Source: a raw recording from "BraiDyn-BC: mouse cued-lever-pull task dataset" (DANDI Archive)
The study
25 water-restricted, head-fixed mice were trained over 15 sessions to pull a lever with the right forelimb within 1 s of a tone and hold it for water. The collection links cortex-wide activity to movement and learning.

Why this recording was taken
It is one routine excerpt, not chosen for its content, from training day 9 (33 of 72 trials rewarded) of an awake female VGluT1-Cre::Ai162 mouse, 144 days old. GCaMP6s in excitatory neurons reports population calcium, not single cells, imaged through intact skull. Olfactory bulbs top, visual cortex bottom, left hemisphere left. Left panel: blue-excited fluorescence, fixed contrast. Right: blue minus violet dF/F against each pixel's 25th percentile in this clip, -4.8% (black) to +25.9% (white); some blood-flow signal remains on vessels. Nine raw frames averaged per frame, about 0.3 s apart, 0 to 59.4 s; no scale. Tones (0.2 s): 3.9 (missed), 16.1 (pull too short), 8.7, 38.6, 44.7, 50.8 s (successful). Water: 9.1, 39.1, 45.1, 51.1 s. Pulls and licks also occur outside trials, including pulls at 18.4-34.6 s; licks at 0-2.0 s. Averaging blurs the order of tone, pull and lick.

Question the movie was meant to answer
Where and when does dorsal cortical activity change, if at all, around tones, pulls, licks, water and other movement?

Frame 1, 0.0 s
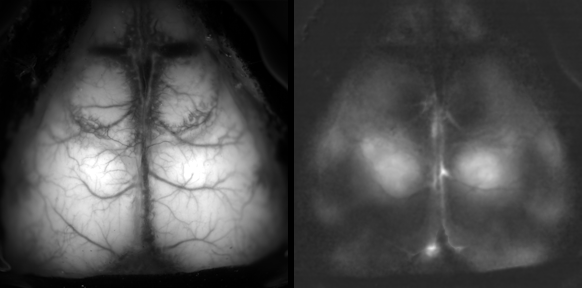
The dorsal cortex of this awake mouse is a sheet of connected areas: frontal motor cortex behind the olfactory bulbs, somatosensory maps of limbs, face and whiskers toward the middle and sides, retrosplenial cortex along the posterior midline, and visual cortex at the back. Its excitatory neurons carry GCaMP6s, which brightens when firing lets calcium into the cell. Each pixel therefore pools many cell bodies and processes, and the indicator's decay, over a second or so, outlasts brief spiking. The session asks how these areas are recruited when a tone prompts a forelimb pull, water follows and the mouse licks.

No tone has yet sounded in the clip, but the mouse is licking and its cortex is already unevenly active. Calcium is raised in two nearly mirror-image central territories, probably limb somatosensory cortex with neighbouring motor cortex; the left one extends further forward and sideways. Weaker patches flank them laterally, perhaps in face-related or other sensory cortex, while medial frontal and most posterior medial cortex stay low. The central position suggests limb or postural movement alongside licking, though one frame cannot separate these or show when activity began. The sharp signals along the midline sinus and its posterior branches follow vessels and are probably residual blood-flow signal.

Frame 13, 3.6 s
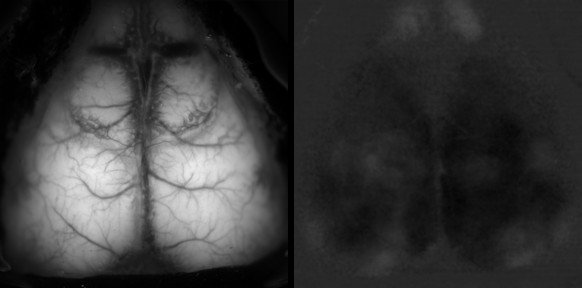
Cortex moves from a lick-associated active state into a quiet one just before the first tone. While the mouse licks, until 2.0 s, calcium stays high in the central, probably limb-related territories, with the left hotspot shifting forward and sideways. These areas do not follow the tongue exactly: the right territory dips to 13% at 1.5 s, then climbs to 22% by 2.4 s, after the last lick contact. Indicator decay cannot produce a rise, so continuing limb or postural movement probably keeps these neurons firing.

Posterior cortex follows a different course: probably visual areas brighten on both sides at 2.4–3.0 s, peaking as the central signal begins to fade, perhaps through an arousal change or visual input. By 3.6 s nearly all dorsal cortex is at or below its reference level, consistent with a widespread drop in excitatory firing. The olfactory bulbs, brighter from about 1.2 s, fade but stay above cortex, possibly reflecting sniffing.

The midline vessel signal collapses between 1.8 and 2.4 s, as licking stops. The brain surface does not measurably shift sideways, so a lick-linked change in the sinus's blood volume, or a small change in depth, is the likelier source.

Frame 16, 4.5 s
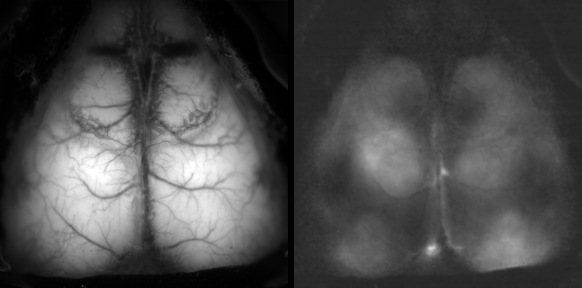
Dorsal cortex leaves its quiet state at the first tone, at 3.9 s, and the mouse answers by licking rather than pulling: lick contacts begin at 4.1 s and the lever is not moved. The right, probably visual, cortex brightens first, by 3.9 s, while most other areas are still low. By 4.2 s, and more strongly by 4.5 s, calcium rises in both central limb-related territories, frontal-lateral motor cortex and left posterior cortex. Medial frontal patches and retrosplenial cortex lag, and the olfactory bulbs fade.

This breadth fits licking, with the face, limb and postural movement that goes with it, better than an isolated auditory response; auditory cortex lies at the far lateral edge and shows no distinct focus. The left central territory is strongest, opposite the trained forelimb, but it also led during the earlier licking, so the bias does not mean an attempted pull. Only the early visual signal precedes the licks, and arousal or visual input could cause it.

The midline vessel signal returns by 4.2 s together with the licks, as at the start of the clip, and early for a tone-evoked blood-flow response. It probably reflects lick-linked change in the sinus.

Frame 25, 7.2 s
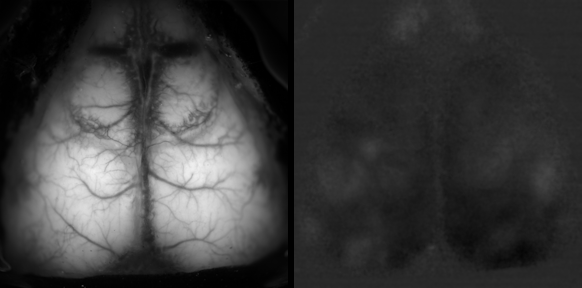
Activity around the missed tone peaks while the mouse licks, then switches off area by area, leaving most of dorsal cortex quiet before the next tone. The left central, probably limb-related territory peaks at 4.8–5.1 s, as licking ends at 5.0 s; its right counterpart is clearest at 5.4 s, so a one-sided lead becomes nearly bilateral. No pull is recorded, so licking and the posture that accompanies it can recruit these territories without the lever.

Frontal-lateral motor cortex is back near reference by 6.0 s, while both central territories fade slowly. Right, probably visual, cortex instead stays high, sharpens into a focus at 6.0–6.3 s and falls below reference by 7.2 s, suggesting a separate visual or arousal-linked drive. The olfactory bulbs brighten from 4.8 s and outlast frontal cortex, possibly through sniffing. Faint lateral patches at 7.2 s may be whisker-related.

The midline vessels lose their brightness between 4.8 and 5.4 s, again as licking stops, and delayed blood-volume change may deepen the later fall.

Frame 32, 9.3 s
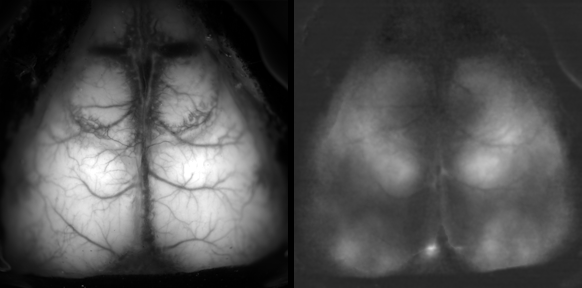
Visual cortex wakes before the second tone, then the rewarded trial recruits sensorimotor cortex on both sides. By 7.8 s, probable visual areas brighten bilaterally, followed by lateral sensory cortex and the olfactory bulbs by 8.4 s. This pre-tone activity probably reflects arousal, sniffing or self-initiated movement, and it weakens any tone-specific reading of the early visual signal on the missed trial.

The 8.7 s frame adds little. By 9.0 s, with the lever pulled from 8.8 s and licks starting at 9.0 s, calcium rises in both central, probably limb-related territories and in frontal-lateral motor cortex. It climbs further by 9.3 s, just after water. Pull, lick and reward fall within a few tenths of a second, so their shares cannot be separated here. The right central territory is at least as bright as the left, so a right-forelimb command alone cannot explain the pattern; bilateral posture and orofacial movement are likely additions. Retrosplenial cortex stays comparatively low, while the bulbs drop abruptly, perhaps with altered breathing. Midline vessels flip from dark to bright as licking begins, as in the earlier lick bouts.

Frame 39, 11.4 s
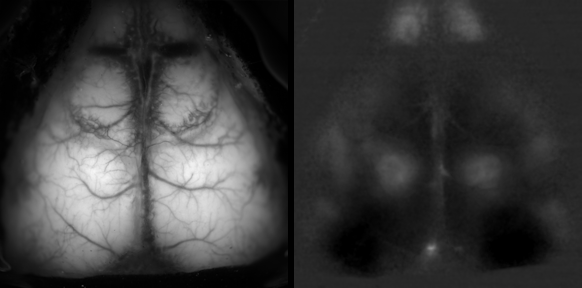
Cortex stays recruited for as long as the mouse pulls the lever and drinks, then passes into a selective shutdown. Both central territories stay high from 9.6 to 10.5 s, the right reaching 18–19% and the left about 15%, matching the pull (to 10.5 s) and the licking (to 10.6 s). Frontal-lateral motor cortex peaks early and fades through 10.8 s. Between 9.9 and 10.8 s, the left territory keeps an anterolateral arm, probably forelimb somatosensory cortex, while the right becomes compact. This left bias suits the trained right forelimb holding the lever, but drinking occupies the same moments and could produce it too. By 11.4 s only compact medial foci persist, probably hindlimb or trunk cortex, sustained by posture or by indicator decay.

Visual cortex loses its activity earlier and goes further: it is dark on the right by 11.1 s and deeply below reference on both sides by 11.4 s. Its areal, non-vascular outline favours reduced excitatory firing, perhaps as arousal falls or movement ends, though delayed blood-volume change could deepen it. The olfactory bulbs rebound at 9.9 s and stay active, consistent with renewed sniffing and independent of the cortical decline.

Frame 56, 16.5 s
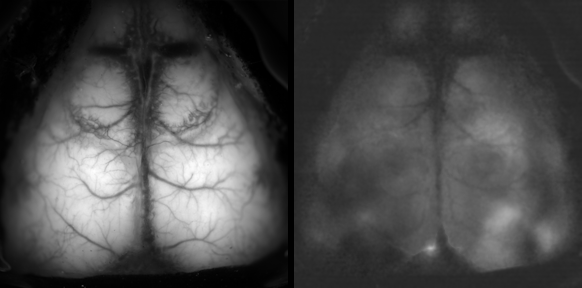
Dorsal cortex passes through brief, shifting local activity into near-quiet, then activates broadly around the third tone (16.1 s). Both central limb foci brighten again by 12.3 s, so they were not simply indicator decay, as I allowed at 11.4 s; a short uncued pull with licks at 11.8–12.1 s explains them. Visual cortex recovers on both sides at the same time.

By 14.1 s a different combination appears: medial frontal cortex reaches 7–9%, with lateral somatosensory patches, right visual and retrosplenial cortex, while the limb territories lie below reference. Medial frontal cortex here matches whisker motor cortex, whose stimulation evokes whisking (PMC5196025), so whisking is a good guess, though unseen. By 15.6 s little remains.

At 16.5 s, with pull and licks both begun at 16.3 s, calcium is raised in frontal motor, right anterolateral sensorimotor and retrosplenial cortex, with the strongest foci in right visual cortex and far lateral posterior cortex, perhaps higher visual or auditory. The medial limb territories are still comparatively dim. The right visual focus was already faintly present at 15.9 s, before the tone, so it need not be a tone response.

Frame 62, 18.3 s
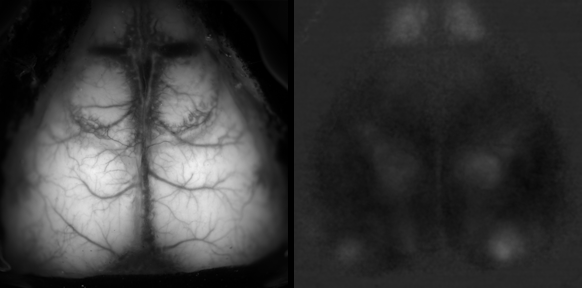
The failed pull recruits sensorimotor cortex without any water. The lever is pulled at 16.3–17.2 s and the mouse licks at 16.3–17.1 s, so pulling and licking coincide here too. By 16.8 s calcium rises in frontal motor cortex on both sides and in right anterolateral, probably forelimb sensorimotor, cortex while the early right visual focus fades. Activity then concentrates in both medial, probably hindlimb or trunk, foci, peaking near 17.4 s with the right brighter. This resembles the rewarded pull, so water is not needed for the pattern. The medial shift may reflect postural bracing or sensory feedback. Right anterolateral cortex leads left although the right forelimb pulls, so the trained limb alone does not set the pattern.

Between 17.7 and 18.3 s most of cortex falls below reference. The right limb focus halves in about 0.3 s, slightly faster than the 0.4–0.65 s half-decay reported for GCaMP6s in transgenic mice (PMC4177405), so firing probably stops abruptly, with some blood-volume loss added. The olfactory bulbs, dim at 16.8–17.1 s, rebound as frontal cortex fades, again consistent with altered breathing, then sniffing. By 18.3 s a new visual focus, farther back than the 16.5 s one and stronger on the right, stands out just before the next pulls.

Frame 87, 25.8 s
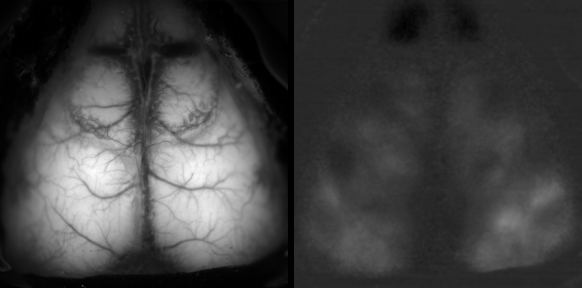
With no tone, water or licking, cortex alternates between sensorimotor, visual and midline states, and the brief pulls outside trials do not map simply onto them. A short pull at 18.4 s is followed not by limb activation but by a fall, with both central territories well below reference by 19.5 s. By 20.7 s they and adjoining motor cortex are active on both sides, more strongly on the right, yet no pull is recorded then, so another limb or postural movement is the likelier cause. It fades by 21.3 s.

By 23.4 s visual cortex is bright on both sides while frontal and limb cortex dim. From 24.0 to 24.9 s limb cortex is strongly suppressed, but medial frontal and retrosplenial cortex stay relatively higher, a midline pattern perhaps linked to a pause in movement. With a pull at 25.1–25.5 s, medial frontal, retrosplenial and posterolateral cortex rise to 5–9%, limb cortex returns only weakly, and visual and posterolateral activity remains strongest on the right at 25.8 s. This recurrence further weakens a tone-specific visual reading.

The olfactory bulbs fall far below reference by 24.6 s and stay low, perhaps because sniffing slows.

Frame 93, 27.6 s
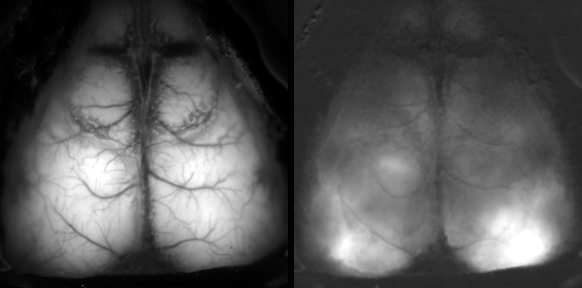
Cortex sinks into its deepest suppression so far, then rebounds within about a second into its strongest visual activation, as the mouse begins a long pull outside any trial. By 26.7 s central and lateral sensorimotor cortex lies far below reference on both sides, while right visual cortex holds up best and medial frontal cortex is less affected. This resembles the midline pattern at 24.6 s and probably reflects a lull in firing between two pulls.

The lever moves from 26.9 s, with no tone, water or licking. From 27.3 s visual cortex climbs on both sides, most strongly on the right, to about 19–25% by 27.6 s. A compact left limb focus rises to 15%, with its right counterpart at half that. The left lead suits the right forelimb that pulls, although the medial position could equally mean hindlimb or trunk bracing. The visual surge probably reflects arousal or movement, though visual input is possible; earlier pulls did not raise visual cortex this much. The olfactory bulbs recover only at 27.6 s.

Midline vessels flash bright at 27.0 s and turn dark by 27.6 s, so blood volume may exaggerate the cortex-wide swing, but explains the areal foci less readily.

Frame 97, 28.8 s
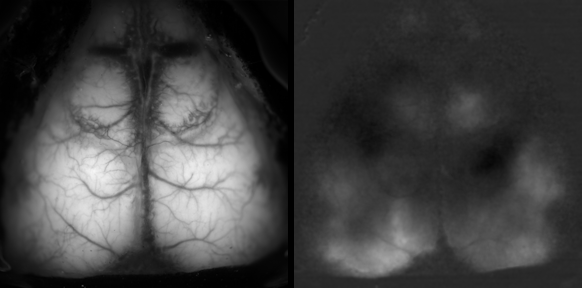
Cortex drops out of its visual surge within a second although the lever is still pulled, so the surge marks the start of this pull rather than its duration. Sensorimotor cortex is suppressed while visual and medial frontal cortex stay relatively active. Visual cortex peaks at 27.9 s, as medial frontal motor patches and the olfactory bulbs brighten, perhaps with a burst of arousal and sniffing. Right visual cortex then falls faster than left, so by 28.8 s the bias has reversed. A left posteromedial focus, probably higher visual cortex or its retrosplenial border, stands out because it fades more slowly than its neighbours.

The left limb focus peaks at 18% at 27.9 s and fades steadily, while the right limb territory reaches only half that and falls below reference by 28.5 s. Left anterolateral cortex is suppressed too. This left-biased focus differs from the bilateral rewarded pull and suits a right-forelimb pull made without licking. Lateral patches, probably whisker-related or posterolateral sensory, persist longer.

The drop is about as fast as GCaMP6s can report, so firing must have fallen sharply; fading vessel contrast suggests that blood volume may add to it.

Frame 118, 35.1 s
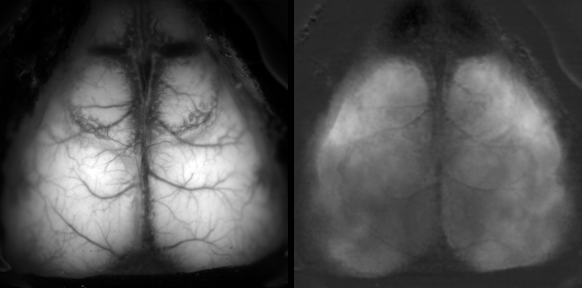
Cortex passes through a mostly quiet spell broken by two distinct states, then switches within half a second into its broadest frontal activation so far. At 30.0 s both central limb territories and lateral sensorimotor cortex are far below reference. At 30.3–30.6 s medial frontal cortex jumps to 7–10% and lateral somatosensory patches to 7–9% on both sides, with limb cortex still suppressed. Medial frontal cortex here matches whisker motor cortex, reciprocal partner of barrel cortex (PMC5196025), so a whisking bout is likely, though a brief pull is recorded at 30.3 s. Nearly everything sits near reference by 31.8 s.

After another brief pull at 32.8 s, visual cortex brightens on both sides, peaking at 33.6–33.9 s while limb cortex is suppressed. The last out-of-trial pull is at 34.6 s. From 34.8 s frontal-lateral motor and anterolateral sensorimotor cortex rise bilaterally, reaching about 15% by 35.1 s, limb cortex less, and retrosplenial cortex least. The pull is a plausible trigger; the lateral emphasis suggests added orofacial or whisker movement, with no lick recorded. The olfactory bulbs dim before this surge, perhaps with altered breathing.

Dark vessels crossing the active area suggest that blood flow adds to the signal.

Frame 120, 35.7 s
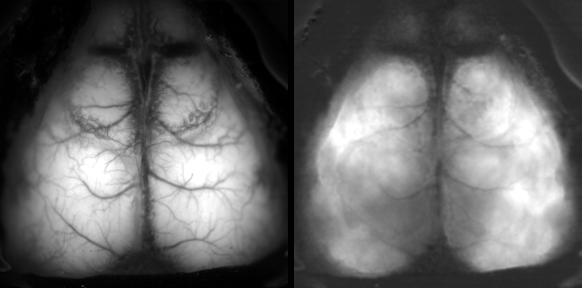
Cortex escalates into its most widespread activation yet, with no tone, water or lick. The rise began at 34.8 s, just after the last out-of-trial pull at 34.6 s, so the pull may have started it, but it keeps growing a second later. The body-load sensor stays below its session average over 34–36 s, so grooming or a postural struggle is unlikely. Whisking or other facial movement, which that sensor could miss, with high arousal, seems likelier.

Frontal-lateral motor and anterolateral sensorimotor cortex lead and keep climbing on both sides to 19–25%, and limb cortex follows. By 35.4 s an intense focus ignites in right posterolateral cortex, probably posterior whisker cortex bordering higher visual areas. It grows by 35.7 s as right visual cortex fills in, while the left side responds less. This bias could reflect left-whisker input, though the movement is unseen. Retrosplenial cortex rises least.

The olfactory bulbs recover from deep suppression to slightly above reference, perhaps as sniffing resumes; here they rise together with frontal cortex. The raw fluorescence brightens by over 10% too, supporting a real calcium rise.

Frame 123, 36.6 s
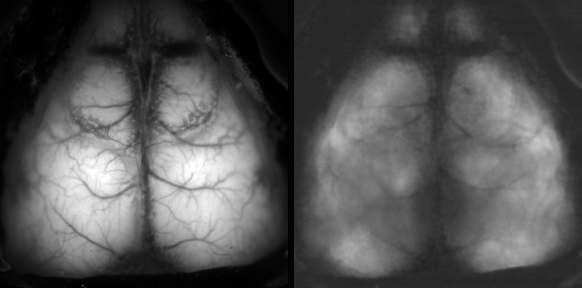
Cortex winds down from its broadest activation, area by area. Right posterolateral cortex starts first, its focus dropping from about 24% at 35.7 s to 17% at 36.3 s while frontal-lateral cortex still holds near 20%. Frontal-lateral motor and anterolateral sensorimotor cortex then fall quickly on both sides, to 12–15% at 36.6 s, by which time posterolateral cortex is at a similar level. A decline over about a second can reflect GCaMP6s decay after firing has fallen, so the remaining signal need not mean continued movement; the early posterolateral loss suggests that its drive was briefer.

The left limb territory does something different: a compact medial focus, probably hindlimb or trunk cortex, reaches its maximum at 36.3 s and persists while its surroundings dim. Its right counterpart remains broader. The body-load sensor reads well below average from 36 s, so only a small postural adjustment, if any, can be involved. Right visual cortex loses most of its lead over left, and retrosplenial cortex falls to near reference.

The olfactory bulbs brighten as cortex fades, perhaps marking renewed sniffing.

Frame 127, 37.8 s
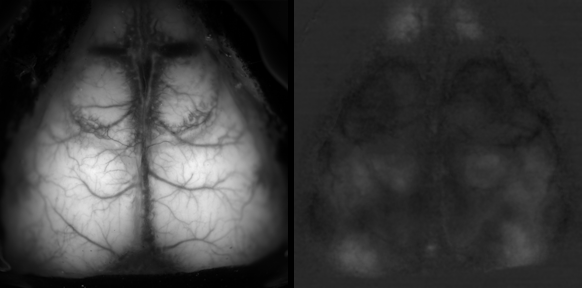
Cortex completes its shutdown in two steps, ending quiet less than a second before the next tone. Frontal-lateral motor and anterolateral sensorimotor cortex keep fading by 36.9 s, but both central limb territories, right posterolateral and visual cortex hold level at about 10–13% until 37.2 s. The right limb territory condenses into a compact oval opposite the left focus, so the one-sided contrast I drew at 36.6 s was short-lived. The body-load sensor is still well below average, so bilateral postural adjustment can only be slight.

The broad fall then steepens after 37.2 s, and frontal cortex drops below reference by 37.8 s. Pure GCaMP6s decay would slow rather than accelerate, so firing outside frontal cortex probably continued until about 37.2 s and then stopped, with delayed blood-volume change perhaps deepening the loss; the right lateral vessel is especially dark.

Bilateral visual patches, faint limb foci and the olfactory bulbs outlast the rest. Relatively high visual activity with quiet frontal cortex resembles the state before the first rewarded pull, but it also occurs without tones, so it need not signal preparation.

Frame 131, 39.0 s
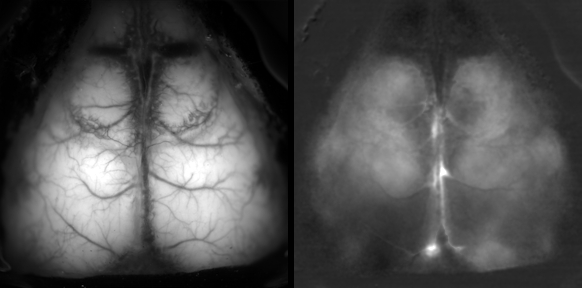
The second rewarded trial recruits motor and limb cortex together within a few tenths of a second of the tone at 38.6 s; pull and licking both start at 38.8 s. Before the tone, lateral, probably whisker-related, patches brighten on both sides at 38.1 s, then weaken. Visual cortex falls well below reference by 38.4 s, so the visual-high state I noted at 37.8 s is not needed for a successful pull.

By 38.7 s frontal motor cortex stands out on both sides, but the left limb territory has risen by as much from a lower starting level, so this clip does not show motor cortex leading. By 39.0 s both central, probably limb-related, territories reach 11–14% and frontal-lateral cortex 8–9%, consistent with a motor command, movement and sensory feedback blurred together. The left limb focus is slightly brighter, which suits the right forelimb, but recruitment is again bilateral. Small medial frontal areas are left behind, and retrosplenial cortex stays low. The rise at 38.7 s precedes water at 39.1 s, so reward cannot initiate it.

The olfactory bulbs dim as in earlier pulls. Midline vessels brighten to over 20% with the licks, as in earlier lick bouts.

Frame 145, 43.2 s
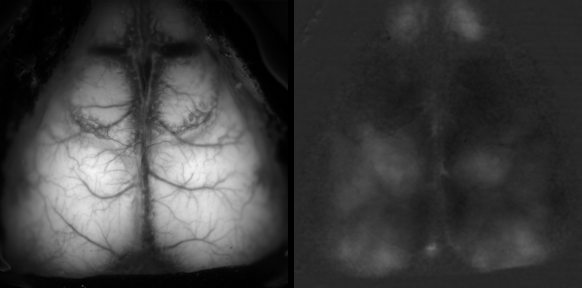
Reward-period activity narrows from motor cortex into limb cortex, then gives way to a visual state before the next tone. Frontal-lateral motor cortex is still strong on both sides at 39.6 s but fades by 40.5 s. Both central limb territories climb to about 20% at 41.1 s, two seconds after water and after the lever is released at 40.6 s, while licking goes on to 41.8 s and the body-load sensor reads its highest value of the clip. Drinking and body movement therefore explain this peak better than the pull. The left again extends an anterolateral arm, strongest at 41.1 s, so holding the lever is not needed for it; drinking posture or paw release may drive it. Limb activity is still 16–17% at 42.6 s, after licking, and falls to 3–4% by 43.2 s.

Visual cortex, low through the limb peak, brightens on both sides by 42.6 s, whereas after the first reward it was suppressed as limb activity waned; arousal or later movement probably matters more than reward itself. The fall of most areas by 43.2 s is rapid, so blood volume may add to it. The olfactory bulbs rebound from 40.5 s and peak near 42.6 s, again consistent with sniffing.

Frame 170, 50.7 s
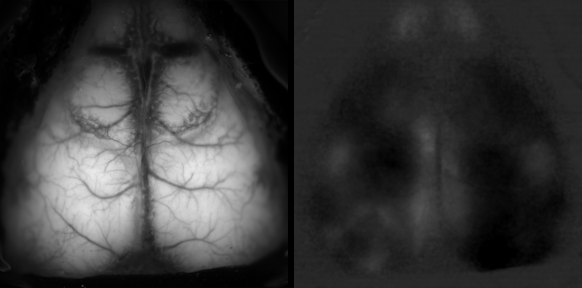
The third successful trial starts from sensorimotor cortex that is already active. The mouse licks at 43.4–43.9 s without touching off a recorded pull, and by 44.1 s, before the tone at 44.7 s, the left central territory is bright, including its anterolateral arm, while its right counterpart is weaker. Licking or the posture that goes with it therefore seems enough to recruit the arm.

The lever is pulled at 44.9–45.9 s and licking lasts to 47.4 s. Frontal-lateral motor cortex strengthens bilaterally by 45.6 s, then fades, while both limb territories keep rising after the lever is released, to 22% on both sides at 47.7 s; the right one catches up with a jump at 47.1 s. Body load is more than twice average then, so drinking and body movement probably sustain firing rather than the pull. Limb cortex is still strong at 48.3 s. The bulbs brighten again.

By 50.7 s limb and right visual cortex are deeply suppressed, while retrosplenial cortex, the midline part of frontal cortex and lateral, perhaps whisker-related, patches stay higher. This midline state, seen at 24.6 s shortly before an out-of-trial pull, now immediately precedes a tone that will be answered successfully.

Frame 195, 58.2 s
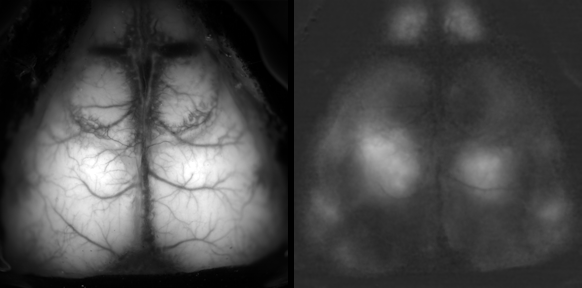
The fourth rewarded trial switches cortex from midline-biased suppression to bilateral sensorimotor activity. The lever is pulled from 50.9 s and licks start at 51.0 s. By 51.9 s, about 0.8 s after water, both limb territories are bright, the right slightly broader, with moderate frontal-lateral motor activity. By 53.1 s motor cortex has faded and the left territory regains its anterolateral arm, while visual cortex and the olfactory bulbs brighten. The midline vessels flash as licking begins.

The lever then stays pulled almost without a break until 57.5 s, yet limb activity waxes and wanes, so holding it does not by itself keep sensorimotor cortex active. Limb activity is weak at 54.6 s, between lick bouts, while far-lateral frontal bands, perhaps orofacial cortex, stand out. It returns to 12% with licks at 54.7–55.5 s, and the left arm and both visual areas are active at 55.8 s. Nearly everything is quiet at 57.0 s. Another lick bout, at 57.1–57.9 s, then accompanies a strong rise, so that by 58.2 s both limb territories are active again, the left larger, with small posterolateral foci. Licking, with limb or postural movement or lever release, explains this last rise without a tone or water.

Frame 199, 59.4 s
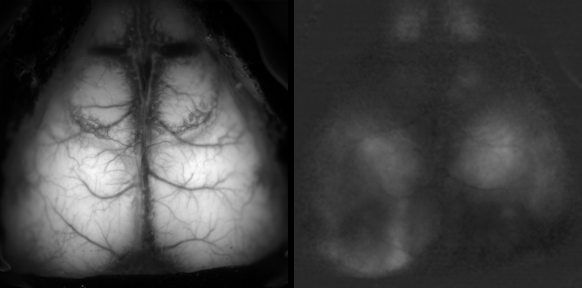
Limb activity wanes on both sides after the last lick at 57.9 s, then returns with a tilt toward the right, with no tone, water, pull or lick recorded. Both territories are still 12% at 58.5 s and fade together to 4–6% by 59.1 s; frontal motor cortex and the posterolateral foci are lost by 58.8 s. At 59.4 s the right territory re-expands forward and sideways, joined by a lateral, perhaps whisker-related, band, while the left recovers only slightly. This probably reflects a new movement or postural shift favouring the left body; visible vessels within the area suggest blood flow adds to it.

Posterior cortex becomes asymmetric too. From 58.5 s a left strip, probably medial visual cortex along the retrosplenial border, brightens and curves around a suppressed patch, while right visual cortex falls far below reference by 58.8 s. A left posteromedial focus also stood out at 28.8 s, but there it was the slow tail of a bilateral surge, so the two need not share a cause; one-sided visual input or orienting is possible here. The olfactory bulbs dim from 58.8 s, perhaps as sniffing slows.

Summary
Dorsal cortex works as linked areas whose excitatory neurons change activity in shifting combinations, reported here by pooled GCaMP6s calcium. Central limb territories were active during licking at 0.0 s, and most cortex was quiet by 3.6 s. On the missed trial the mouse licked without pulling, and frontal-lateral motor and limb cortex activated on both sides (4.2–5.4 s). Rewarded trials, where pulling and licking start together, gave a similar pattern, and limb activity outlasted motor activity and often the pull itself (9.0–10.8, 39.0–42.6, 45.6–48.3, 51.9–53.1 s). The unrewarded short pull, also with licks, did the same (16.5–17.7 s).

Without tones or licks, cortex moved between medial frontal and lateral somatosensory activity with suppressed limb cortex (14.1, 30.3 s), a visual surge at the start of a long pull (27.3–28.5 s), and the broadest activation of the clip (34.8–37.2 s), which followed a brief pull while body load was low. Fast vessel signals along the midline followed licking.

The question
The movie answers partly. Bilateral limb and frontal-lateral activity follows licking and body movement more closely than the lever. Limb activity correlates with licking at about 0.65 and with body load at 0.6–0.7, but with pulling at only 0.2–0.3. It averages about 15% during licking without a pull, 3–6% during pulls without licks, and 4% during neither. It wanes while the lever stays pulled (28.5, 54.6, 57.0 s). Pulls still matter in places: the 26.9 s pull raised left limb cortex most, and the broadest activation began just after the 34.6 s pull. Water is not needed for the pattern, and no separate reward signature appeared.

No activity was clearly tone-specific. In this mouse's other clip, missed tones with licks raised frontal and forelimb cortex, but one without licks did not; in another mouse's clip, eleven missed tones without licks gave no frontal rise. Licking, posture and paw movement remain entangled, and averaging, GCaMP6s decay and few events prevent a causal answer.

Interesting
1. The olfactory bulbs often dim as frontal cortex activates and rebound as it fades (9.3–9.9, 16.8–18.0, 39.0–40.5 s). Their signal follows frontal cortex by 0.6–0.9 s (correlation 0.5) and licking by about 1.2 s (0.6), and is low through most of 20–35 s, when the mouse does not lick. Breathing or sniffing may be coordinated with licking. I am moderately sure of the pattern, which fails at 27.9 and 35.4 s, and unsure of the cause. Nasal airflow recording and a calcium-insensitive fluorophore control would test it.

2. The left limb territory repeatedly extends an anterolateral arm (0.6–2.4, 4.8, 9.9–10.8, 41.1, 44.1, 53.1, 58.2 s). This is probably forelimb cortex opposite the trained limb, but it averages 17% in licking without a pull and only 3% in pulls without licks, and right exceeds left at 16.8 and 20.7 s. It may reflect paw or body posture while drinking. I am fairly sure it recurs; the cause is a guess. Paw tracking and forelimb sensory mapping would help.

3. Medial frontal cortex and lateral somatosensory cortex light up together at 14.1 and 30.3–30.6 s while limb cortex is suppressed. The medial frontal site fits whisker motor cortex, linked to barrel cortex and able to drive whisking (PMC5196025), so these may be whisking bouts. Confidence is moderate for the pattern and low for the cause, with only two episodes. Whisker video would decide.

